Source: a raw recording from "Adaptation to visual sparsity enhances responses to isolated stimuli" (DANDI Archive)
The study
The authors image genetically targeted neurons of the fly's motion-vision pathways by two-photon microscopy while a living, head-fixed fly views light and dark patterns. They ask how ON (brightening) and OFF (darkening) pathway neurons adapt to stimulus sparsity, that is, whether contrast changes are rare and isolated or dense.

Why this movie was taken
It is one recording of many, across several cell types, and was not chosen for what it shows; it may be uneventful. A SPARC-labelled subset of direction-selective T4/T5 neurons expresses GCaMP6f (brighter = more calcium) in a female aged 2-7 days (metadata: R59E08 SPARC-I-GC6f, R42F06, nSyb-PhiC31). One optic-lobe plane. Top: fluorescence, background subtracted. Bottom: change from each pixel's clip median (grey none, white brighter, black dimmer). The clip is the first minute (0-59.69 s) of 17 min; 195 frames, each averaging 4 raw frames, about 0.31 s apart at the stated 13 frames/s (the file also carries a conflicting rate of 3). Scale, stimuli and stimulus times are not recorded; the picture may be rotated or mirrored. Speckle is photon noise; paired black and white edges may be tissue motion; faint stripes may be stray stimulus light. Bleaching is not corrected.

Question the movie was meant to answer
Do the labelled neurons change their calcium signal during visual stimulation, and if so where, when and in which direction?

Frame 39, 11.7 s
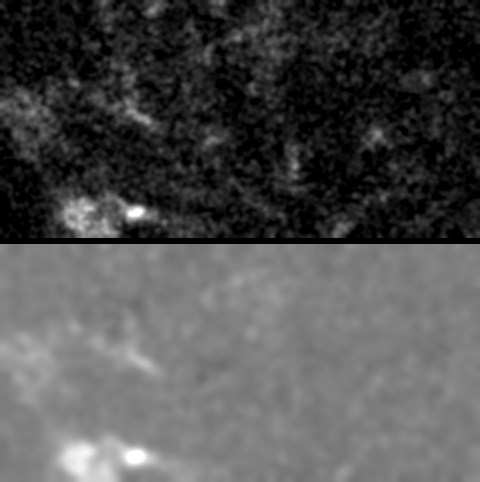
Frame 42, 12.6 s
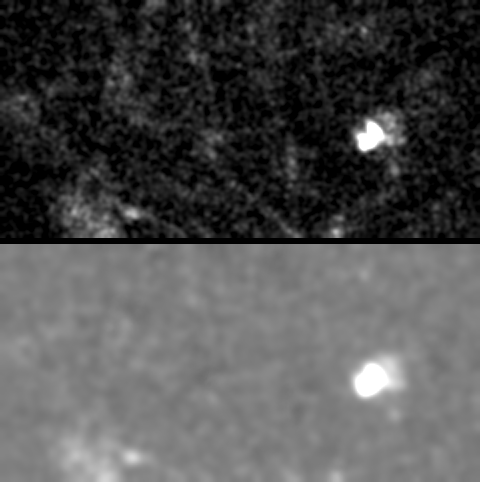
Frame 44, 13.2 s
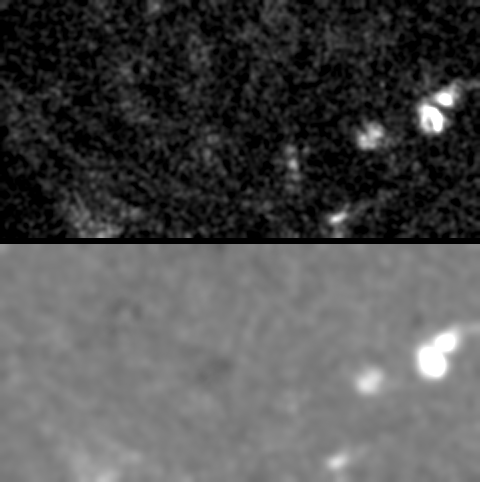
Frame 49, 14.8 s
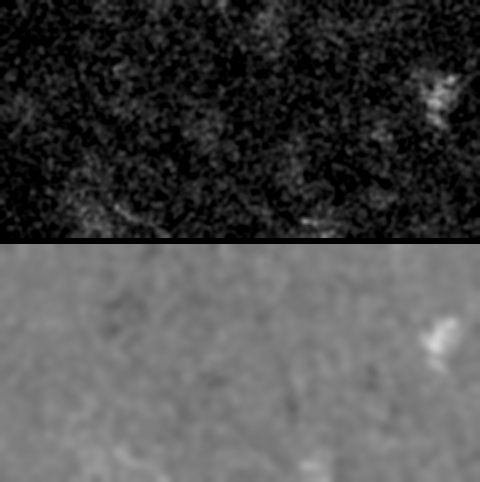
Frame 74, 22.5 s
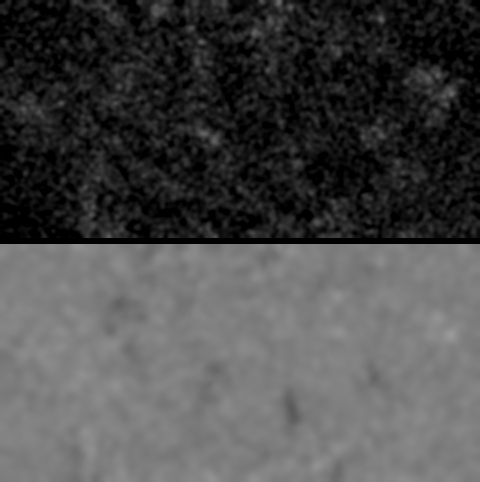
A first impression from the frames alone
Background speckle alternates between coarse and smooth epochs that switch near each volley, a possible hidden record of screen brightness. Seen: speckle is smooth from about 1.5 to 8 s, coarse from about 10 to 22.5 s, smooth from about 23.4 to 32 s, coarse from about 33.8 to 45.8 s, smooth from about 49 to 57.8 s and coarse again at 59.7 s. The switches fall close to the volleys near 11-13, 23-25, 33-35 and 45-47 s. Established: stray light adds photon noise that survives subtraction of its mean. Inference: coarse epochs are a bright screen and smooth epochs a dark one, so volleys 1 and 3 would accompany an ON edge and volleys 2 and 4 an OFF edge. The notes treated stimulus times as unavailable and did not use this cue. Slow changes in focus, tissue baseline or display scaling could mimic it, and the polarity assignment depends on stray light being the cause.

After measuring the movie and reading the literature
Leaked screen light appears to time the stimulus
The graininess of the dark background rises and falls in slow ramps with nearly the same timing in two different flies (2 of 2 matching movies), most likely because light from the visual display leaks into the detector, so the movie carries a hidden, unconfirmed record of when the screen grew brighter or darker.

What could not be tested comes first: there is no stimulus log and no unsubtracted raw data, so the cause is inferred, and ON/OFF sorting of arbors did not replicate. 

Seen: the dark space between arbors is fine-grained for seven seconds, coarsens over about six, stays coarse, and becomes fine again from 20 to 27 s, in two 24-s cycles. Ramps fit better than steps (R2 0.96 against 0.80), so the first reader's epochs are right but its switches are not. 

The grain is not the neurons: it is uncorrelated with arbor brightness (r = -0.12). Extra variance is added in similar amounts to dim and bright pixels, with no lateral shift. That is what extra light on the detector would do, and not what gain, focus or display changes would do. Averaging, smoothing and the per-frame subtraction cannot create it, and the unclipped panel shows it too. A second fly of the same kind, from its own first minute, has the same ramps at the same times (2 of 2 matching movies; r = 0.94), though the flies' calcium signals barely agree (0.14). Smooth periodic traces correlate easily, so the shared phase matters more than r. Three denser movies cannot be read this way. 

Polarity: in L5, listed as an ON-pathway cell, calcium rises with 7 of 7 early noise pulses and decays before the noise ends. Four of 4 later L5 transients lack such a pulse, and two come with falling or low noise, so coarse = bright is likely, not settled. 

Arbors: 37 of 45 onset events in the main movie and 19 of 21 in the second fly fall inside ramps that fill half the time (p = 0.036 and 0.041). In one darkening ramp, peak time marches across the image (rho 0.96, 12 sites); two ramps show a borderline order, one of them reversed, and the fourth shows none. This favours sweeping edges over a uniform fade. Nine of 15 sites favour darkening and five brightening, but the five form three arbor clusters, two of which also answer darkening. Site amplitudes repeat between the two brightening ramps (0.85), not between the two darkening ones (0.06). One reading is that direction differs between sweeps; that is untested, and no cell here is identified as T4 or T5. 

Nearest known work sorts T4- and T5-dominant regions with light and dark edges and says filters kept stimulus light out (PMC10522332); crosstalk itself is well recognised. The source paper's text was not found and its record holds no log. What is left as new is practical: the leak may date the stimulus in raw files that lack a log. The unsubtracted frame mean over 17 min against the log would settle it.

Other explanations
1. Focus or tissue movement: against, no lateral shift, noise rises in dark areas, same timing in another fly. Axial change not measured directly. About 0.01. 
2. Detector gain or laser drift: would scale noise and structure multiplicatively; the variance ratio falls with brightness and the structure slope goes opposite ways in the two flies (0.82, 1.08). About 0.02. 
3. Display scaling or background subtraction: contrast fixed; linear bottom panel shows it. About 0.01. 
4. Out-of-focus calcium: r = -0.12 with tissue and 0.14 between flies' tissue; it does contaminate the dense movies. About 0.02. 
5. Whole-field fade rather than edges: same ramps, but ordered peak times in 1 clear ramp and 2 borderline ramps speak against it; the unordered fourth ramp does not. About 0.2. 
6. Switches at each volley (first reader): replaced by ramps (R2 0.80 vs 0.96).

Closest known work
Nearest: PMC10522332 (opened, passages): fly T4/T5 two-photon imaging, 930 nm, 6-13 Hz, three projector screens; regions called T4- or T5-dominant by responses to light versus dark edges. Same kind of sorting. Differs: it states that filters kept stimulus light out of the images, and it does not use noise. 
PMC9041195 (opened, passages): stimulus-light crosstalk in two-photon imaging; removes it by interleaving instead of reading the stimulus from it. 
PMC7899518 (opened, passages): real-time stray-light subtraction; same problem, different aim. 
PMC5582866 (opened, passages): T4 respond to light-on and T5 to light-off, with a known stimulus. 
PMC7485980 (opened, passages): sought for L5 polarity; passages did not give it. 
Left as new: only the use of background noise as a stimulus clock for recordings without a log; one targeted search found no such use.

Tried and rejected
Step model (R2 0.80 and 0.75). Shared tissue signal as cause of the shared noise (r = 0.14). Reading luminance from 683, Tm3 and Mi1 (noise follows tissue). A small box in movie 738 matches worse (r = 0.48) than the large masks. ON/OFF sorting in movie 738: amplitudes do not repeat (ON1-ON2 -0.06, OFF1-OFF2 -0.09) and peak-time order is not significant (0.21 and 0.77, 4 sites each). Clean ON versus OFF classes in the main movie: rejected as stated before, because 2 of 3 ON-favouring clusters also answer darkening. Eight of 45 onset events are outside any ramp.

